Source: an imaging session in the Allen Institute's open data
# A neuron that fires as licking begins, and falls quiet when its neighbours surge

For twenty minutes, one neuron in a mouse's motor cortex controlled the animal's water. Whenever the cell brightened during a trial, a spout stepped toward the mouth. The obvious way to earn more would seem to be to make the motor cortex busier. In this mouse the busiest moments went with failure. Thirty times, a group of neighbouring cells surged and much of the surrounding population rose with them. During these surges the one cell that mattered lost four fifths of its bursts, and no trial with a surge in its first three seconds was rewarded.

The control neuron was also linked to movement. It tended to fire as the tongue started a run of licks, even when the spout stood still and firing could earn nothing. The session therefore suggests that a cell driving a brain-computer interface stays tied to the animal's actions and to the state of the circuit around it.

## The circuit and the task

The upper layers of motor cortex combine input from sensory cortex, frontal cortex and thalamus, and pass it to deeper neurons that reach the brainstem and spinal cord. Normally nobody knows exactly how one of these cells affects behaviour. An interface makes the link explicit. In published work with this task, mice raise the activity of the chosen neuron within tens of trials, while most of its neighbours change little (Daie and colleagues, 2026, preprint).

Here, 50 hand-picked cells were imaged about 19 times a second, 125 micrometres deep in primary motor cortex, probably at the top of layer 2/3. The mouse, a four-month-old female, carried the red calcium indicator jRGECO1a, which brightens when a neuron fires. Its genotype also gives genetic access to noradrenaline neurons, but nothing here measures them. Its earlier training is unknown.

Each trial began with the spout withdrawing and a sound cue. The control neuron then had ten seconds to bring the spout 7 millimetres closer, in 11 steps, after which a lick released water. The brightness needed to move the spout stayed fixed throughout. The mouse earned water on 49 of 104 trials, the last of which was cut short. It sat head-fixed in a tube, so there was no running to measure. The only evidence of its movements is tongue contact with the spout and tiny shifts of the brain, sampled once a second.

Activity is given below as the percentage by which a cell's fluorescence exceeded its resting level. A burst of the control neuron means a brief peak above 50%.

## The control neuron's bursts grew as rewards became more frequent

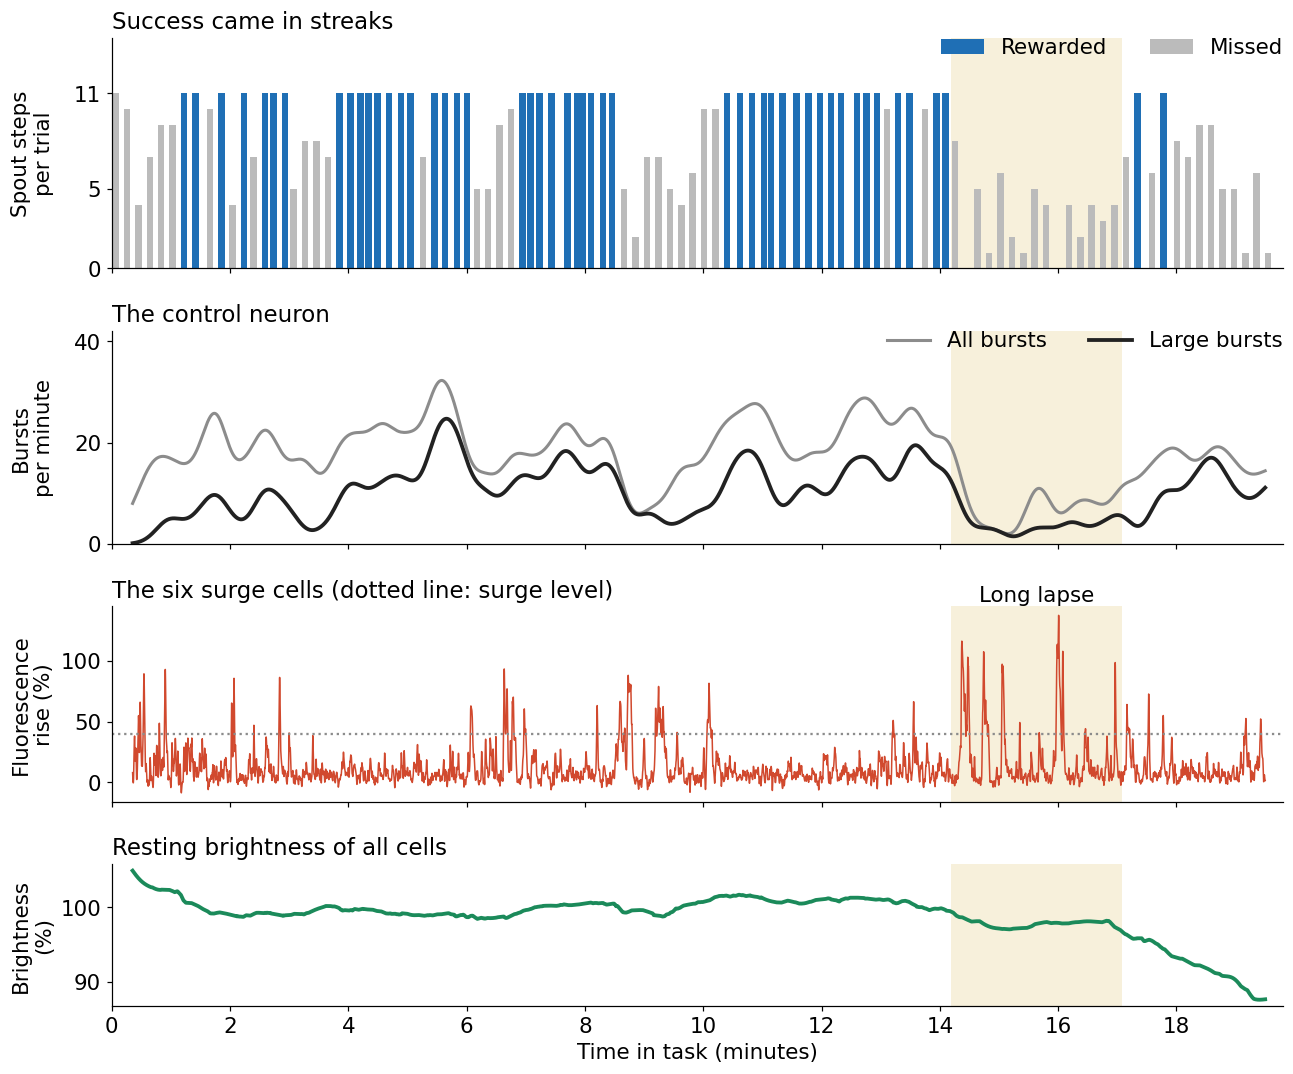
The mouse won 7 of its first 20 trials and 40 of the next 56. On rewarded trials, the median time to bring the spout in went from 7.2 to 5.4 seconds, a change within chance. Between these two periods the control neuron burst only a little more often, going from 17 to 21 times a minute. Its bursts mainly grew taller, from a median of 64% to 82%. Large bursts, above 75%, more than doubled, from 5.6 to 13 a minute. The overall brightness of the cells was the same in both periods.

The neuron delivered the spout in instalments. A typical success took three bursts, and only 31% of the steps came in the final second. This differs from the published pattern, in which most of the spout's travel occurs in the last second before reward.

The control neuron's peaks grew, but so did those of several neighbours, and the evidence for learning is modest. The cell's average activity within trials rose only from 17% to 20%, which is within trial-to-trial variation, and the two periods were marked out after seeing the behaviour. Taller bursts probably contain more spikes. A threshold magnifies such a change, because only the top of each burst moves the spout. Stronger synapses could supply those spikes, but so could a more vigorous version of something the mouse was already doing.

Success also came in streaks, the longest lasting 14 trials. A reward followed a reward 76% of the time, and followed a miss only 22% of the time. The outcome switched 24 times, against 52 expected from the same trials in random order. This suggests a state lasting a minute or more, perhaps sustained by the rewards themselves.

## The same neuron marked the start of licking

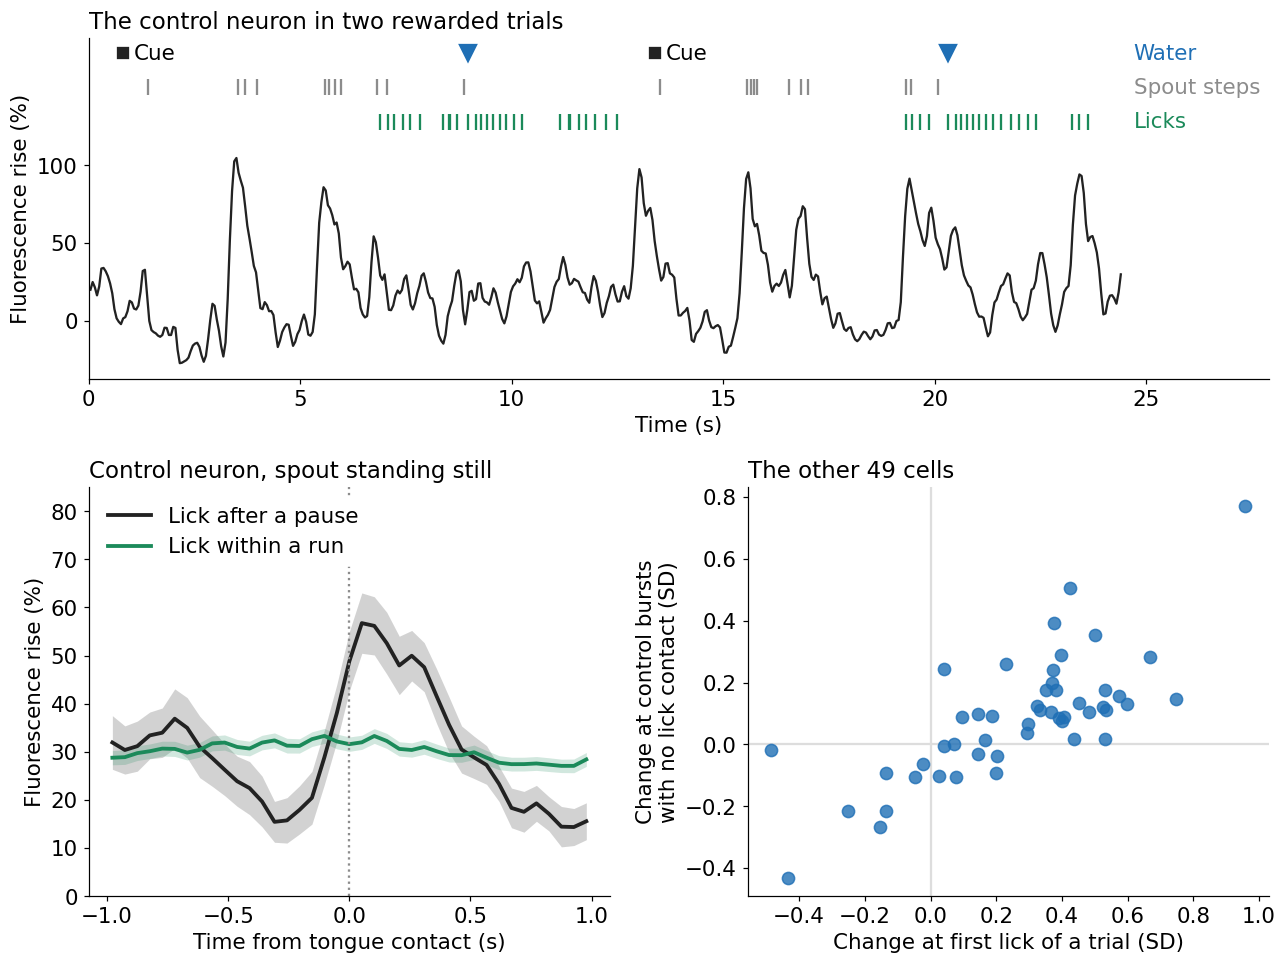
The control neuron burst at 60% of the first tongue contacts in a trial. Taken alone, this means little, because a burst moves the spout and a closer spout is easier to touch. The seconds after a reward provide a cleaner test, since the spout is then parked at the mouth.

On 22 occasions the mouse paused there for more than 0.4 seconds and then resumed licking. The control neuron dipped during the pause and rose by 30 percentage points as licking restarted. It rose on 18 of the 22 occasions. At 431 licks in the middle of a run, its average change was zero (lower left panel; p < 0.001 for the difference). The typical neighbour rose by only 5 points at a restart, and just one rose more than the control neuron, so a general brightening of the tissue does not explain the response. All but one restart came after the first 20 trials, so the link could have been learned during the task.

The rise began about a tenth of a second before the tongue touched, near the limit of the timing. The cell could be helping to launch the movement or receiving a report of it. There was no clear sign of longer preparation. None of the 50 cells changed reliably between 0.7 and 0.2 seconds before a trial's first contact.

The neuron was not counting licks. About one second after water, with the tongue running at more than six licks a second, its activity sank to 12%. By two to three seconds, as licking slowed, it had rebounded to 31%. The brainstem is known to generate the rhythm of licking, and a cortical cell concerned with starting or adjusting a run would have little to do once that rhythm had taken over. The link was loose, however. Only 13 of the 22 restarts carried a full burst, and after a miss the cell also rose by about 20 points when the spout withdrew and the cue sounded.

## Bursts with the spout out of reach partly resembled licks

The tongue usually first reached the spout after seven to nine steps. Earlier licks would have met only air and gone unrecorded. Could the mouse have been driving the spout by reaching for it?

The surrounding cells offer a clue. During 102 bursts well away from any tongue contact, when the spout had typically taken only two steps, the other 49 cells changed much as they did at a real first lick. The correlation between the two patterns was 0.74 (lower right panel, where each cell's change is scaled by its own standard deviation). After these bursts the brain also shifted by an average of 0.09 micrometres. That is tiny, but well beyond chance, and in the same direction as the 0.33 micrometre shift at a real first lick.

Part of the resemblance is built in, because most first licks themselves came with a burst and a step of the spout, which could be heard or felt. For first licks without a burst, the correlation was about 0.5. For licks at the parked spout it was about 0.3, at the edge of chance. The neuron's closest partner joined its bursts during trials but hardly at all when the spout was parked.

My guess is that many bursts accompanied a small movement of the jaw or tongue, and that repeating this movement was the mouse's solution. Video of the face would settle the matter, but none was available for this account.

## The neuron kept bursting when it could earn nothing

During the successful middle period, the control neuron burst 20.6 times a minute while a trial was running and 20.5 times a minute between trials, time mostly spent drinking. Its increased activity was not confined to the time when it was useful.

This had a cost. After a reward, the next trial could not begin until the cell had quietened. None of the first seven rewards was followed by an extra wait of more than half a second, but 17 of the next 40 were, with waits of up to six seconds. The cause was the rebound as drinking slowed. Two to three seconds after water, the cell averaged 54% on delayed trials and 17% on the others.

The link to licking offers a mechanism. A waiting spout invites further licks, those licks come with more bursts, and the bursts keep the spout waiting. This loop is an inference, but it shows how a cell's tie to movement could interfere with the job an interface assigns to it.

## The control neuron fell quiet when its neighbours surged

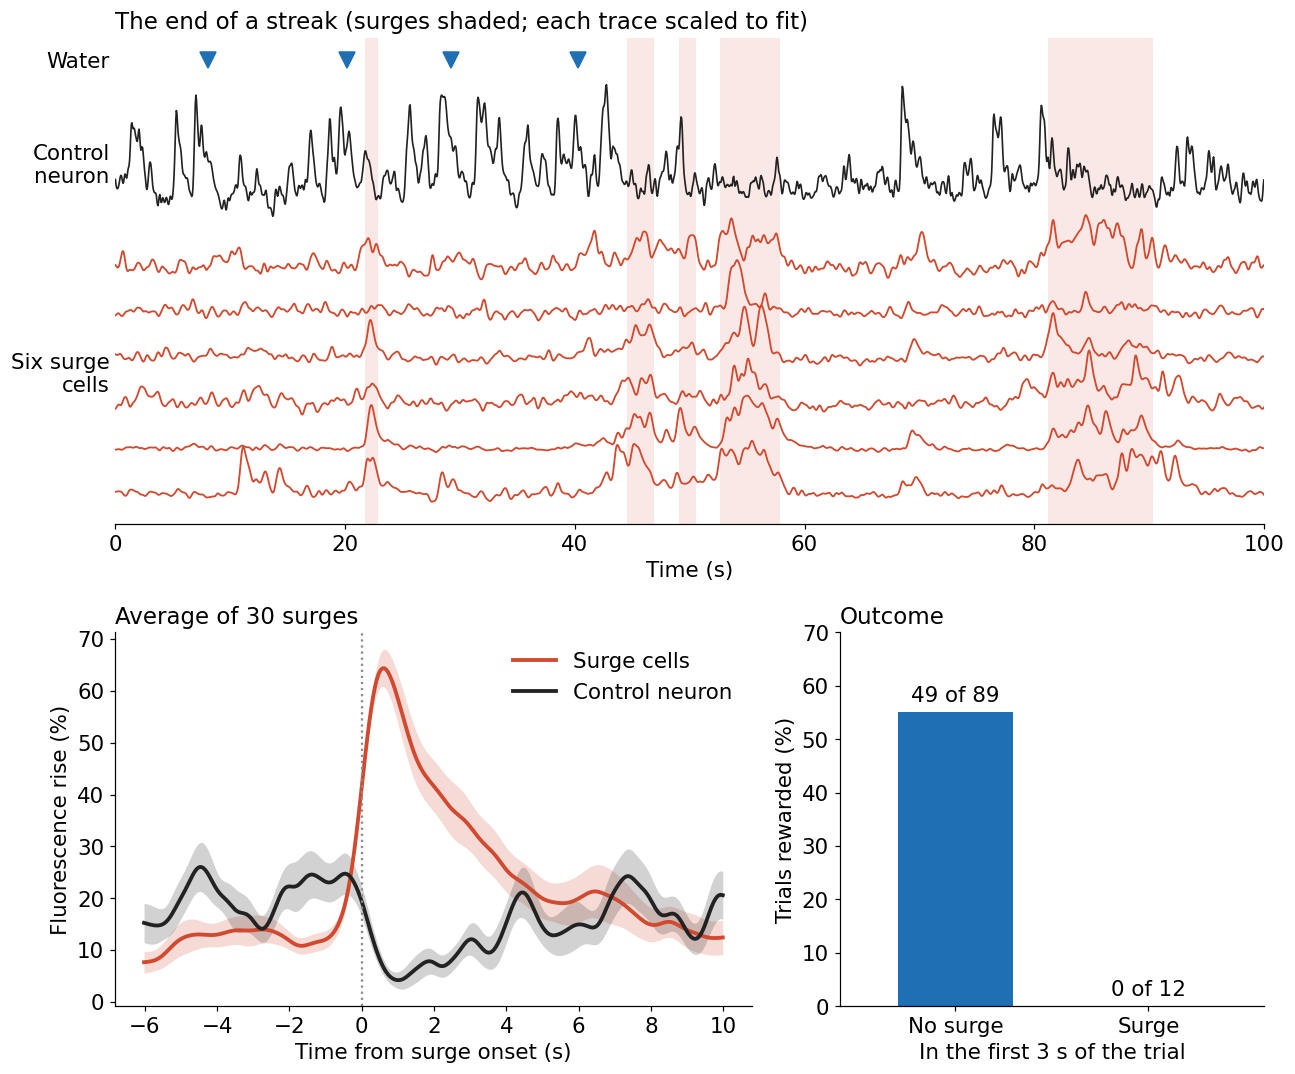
Six cells were tightly linked, with an average pairwise correlation of 0.60, against 0.11 for a typical pair. They were quiet most of the time and then rose together. Their average exceeded 40% in 30 separate surges, which lasted a median of 1.9 seconds and at most 9. Together these filled 7.5% of the session.

The surges spread widely. Of the 50 cells, 37 brightened reliably, and 12 of these by more than 15 points. The smaller rises may be light from surrounding axons and dendrites. Only three cells reliably dimmed, and the control neuron dimmed most. Its bursts fell from 18.6 to 3.5 a minute. It was firing normally in the second before a surge, reached its low point about a second after the onset, and stayed quiet for about two seconds after the surge ended.

Of 12 trials with a surge in their first three seconds, none was rewarded. Of 89 usable trials without one, 49 were. Surges clustered in bad stretches, but even allowing for the previous trial's outcome, about four of the 12 should have succeeded. Counting weaker surges as well gave 3 successes in 23 trials.

The drop is unlikely to be an optical accident. Stray light from active neighbours would brighten the control neuron. Slipping out of view would lower its resting brightness, which changed by only 2%. In the 15 surges with the least brain movement, under half a micrometre, the cell still burst only five times a minute.

The surges probably accompanied movement. Away from tongue contacts, the brain moved 1.8 times as much during surges as at other times. But they did not replace licking. Of the 15 surges with the spout within reach, 14 included licks. While the mouse licked, the control neuron burst about 4 times a minute inside surges and 26 times outside them. A shift of posture or a more effortful kind of licking would both fit.

Other work shows that movement can suppress motor cortex neurons. In the whisker motor area, many layer 2/3 cells fall quiet as whisking begins (Sreenivasan and colleagues, 2016). In deeper layers, movement quietens some cells and excites others, with the excitation depending on noradrenaline (Schiemann and colleagues, 2015). Here, the surge cells might recruit local inhibitory neurons that suppress the control neuron. Alternatively, a change in movement or arousal might excite them while withdrawing its input. These recordings cannot separate the two.

## The final collapse had two different parts

The mouse won only 2 of its last 28 trials. This looks like a sated animal giving up, but the cells show two separate events, visible at the right of the first figure.

The first was a real lapse, covering 15 trials and three minutes. The control neuron fell to seven bursts a minute, and surges occupied 17% of the time, up from 6%. Surges were not the whole explanation. Even between them, the cell burst only 10 times a minute, compared with 22 earlier. Nor were they simply an off switch, since surges accompanied by dry licking also came shortly before recoveries. Mice in other tasks drift between engaged and disengaged states that track arousal and uninstructed movement (Hulsey and colleagues, 2024). A slow change of that kind may have underlain both the extra surges and the quiet control neuron.

The image shifted by a few micrometres early in this lapse, so an optical contribution cannot be excluded. But the remaining bursts kept their size, 79% against 82%, and the cell later recovered with much of the shift still present.

The second event was probably a failure of the measurement. Over the next 12 trials the control neuron came back to 16 bursts a minute, with a median height of 88%. Meanwhile the whole population dimmed, for an unknown reason, by 7% on average. Because the spout responded to absolute brightness, healthy bursts now moved it less. A simple rule relating brightness to steps reproduced 91% of the session's outcomes. With the lost brightness restored, it predicts that about 8 of these 12 trials would have succeeded, where only 2 did. Restoring brightness rescues just 1 of the 15 trials in the lapse. The neuron had largely returned to work, and the apparatus rarely paid it.

## Four cells preferred drinking to dry licking

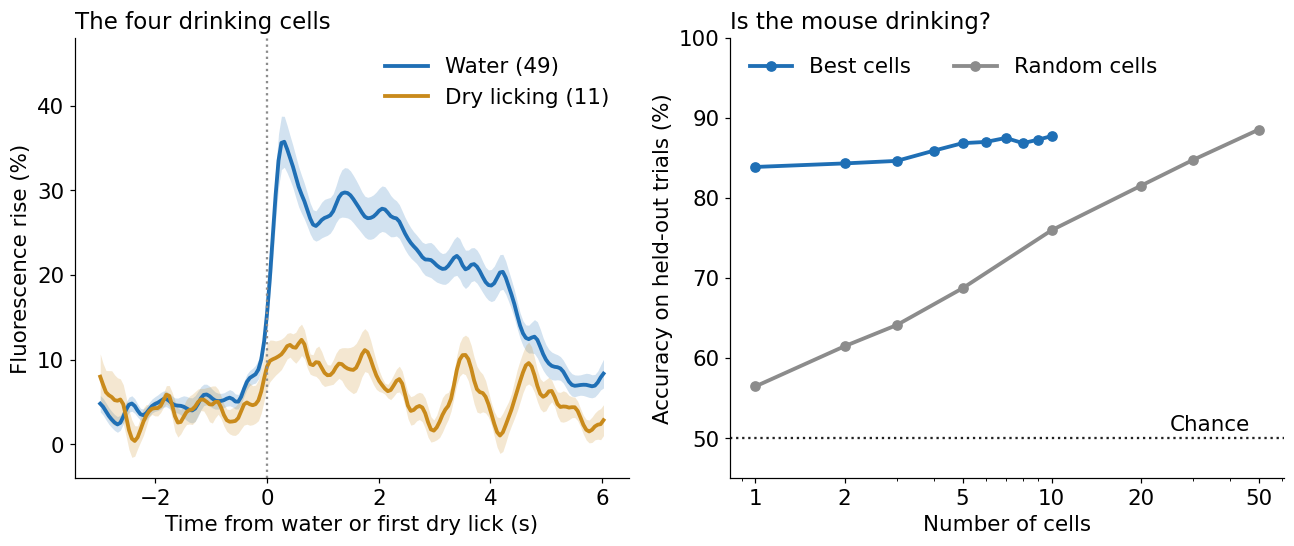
Sixteen of the 50 cells rose after water. Many of them responded about as well to licking a dry spout, but one correlated group of four did not. These cells rose within about a quarter of a second of water. Over the first two seconds they gained 26 points, compared with 6 points during 11 bouts of dry licking.

Their fall at four seconds coincided with the spout's usual withdrawal. Five seconds after water they averaged 22% if the spout was still there and 9% if it had gone. They also rose by 21 points when licking restarted at the parked spout, so they followed ongoing licking there, not just the arrival of the drop.

Dry licking was sparser, but speed does not account for the difference. During equally fast licks, the group averaged 30% with water and 9% without. Brain displacement was similar in the two cases, about 0.5 and 0.3 micrometres. The dry spout was always farther away, however, so water and tongue reach cannot be separated.

The drinking cells could be reporting fluid in the mouth, swallowing, a different tongue movement or reward itself. Reward responses are known in motor cortex, where those of pyramidal cells fade over days of training (Lee and colleagues, 2022). This group showed no overall decline across 49 rewards, although one member weakened and another strengthened. A cell outside the group did the reverse of these four. It was active while the mouse waited for the spout and fell from 16% to 3% during drinking. It was also one of the three cells that dimmed in surges.

Very few cells were needed to read out drinking. On held-out trials, one second of activity from the best cell distinguished drinking from all other times with 84% accuracy, where chance is 50%. The best five cells gave 87%, and all 50 gave about 88%. Ten cells picked at random gave only 76%, so the signal was concentrated in a few neurons.

Coming success was much harder to read. The other 49 cells together, over a trial's first three seconds, predicted its outcome with 57% accuracy, no better than chance. The average of the six surge cells reached 72%, still short of the 76% obtained by assuming that the last outcome would repeat.

## What this session adds

These are correlations among 50 selected cells in one mouse on one day, not a census of motor cortex. Within those limits, a small patch of cortex held overlapping sets of cells active at the start of licking, during drinking and in surges. The cell that rose most at lick restarts also joined the surges, whereas the control neuron did the opposite. The interface worked when the control neuron produced repeated large bursts, and it stalled during surges. If this reading is right, attaching the spout to one of the surge cells should reverse the relationship, and trials with surges would become the rewarded ones.

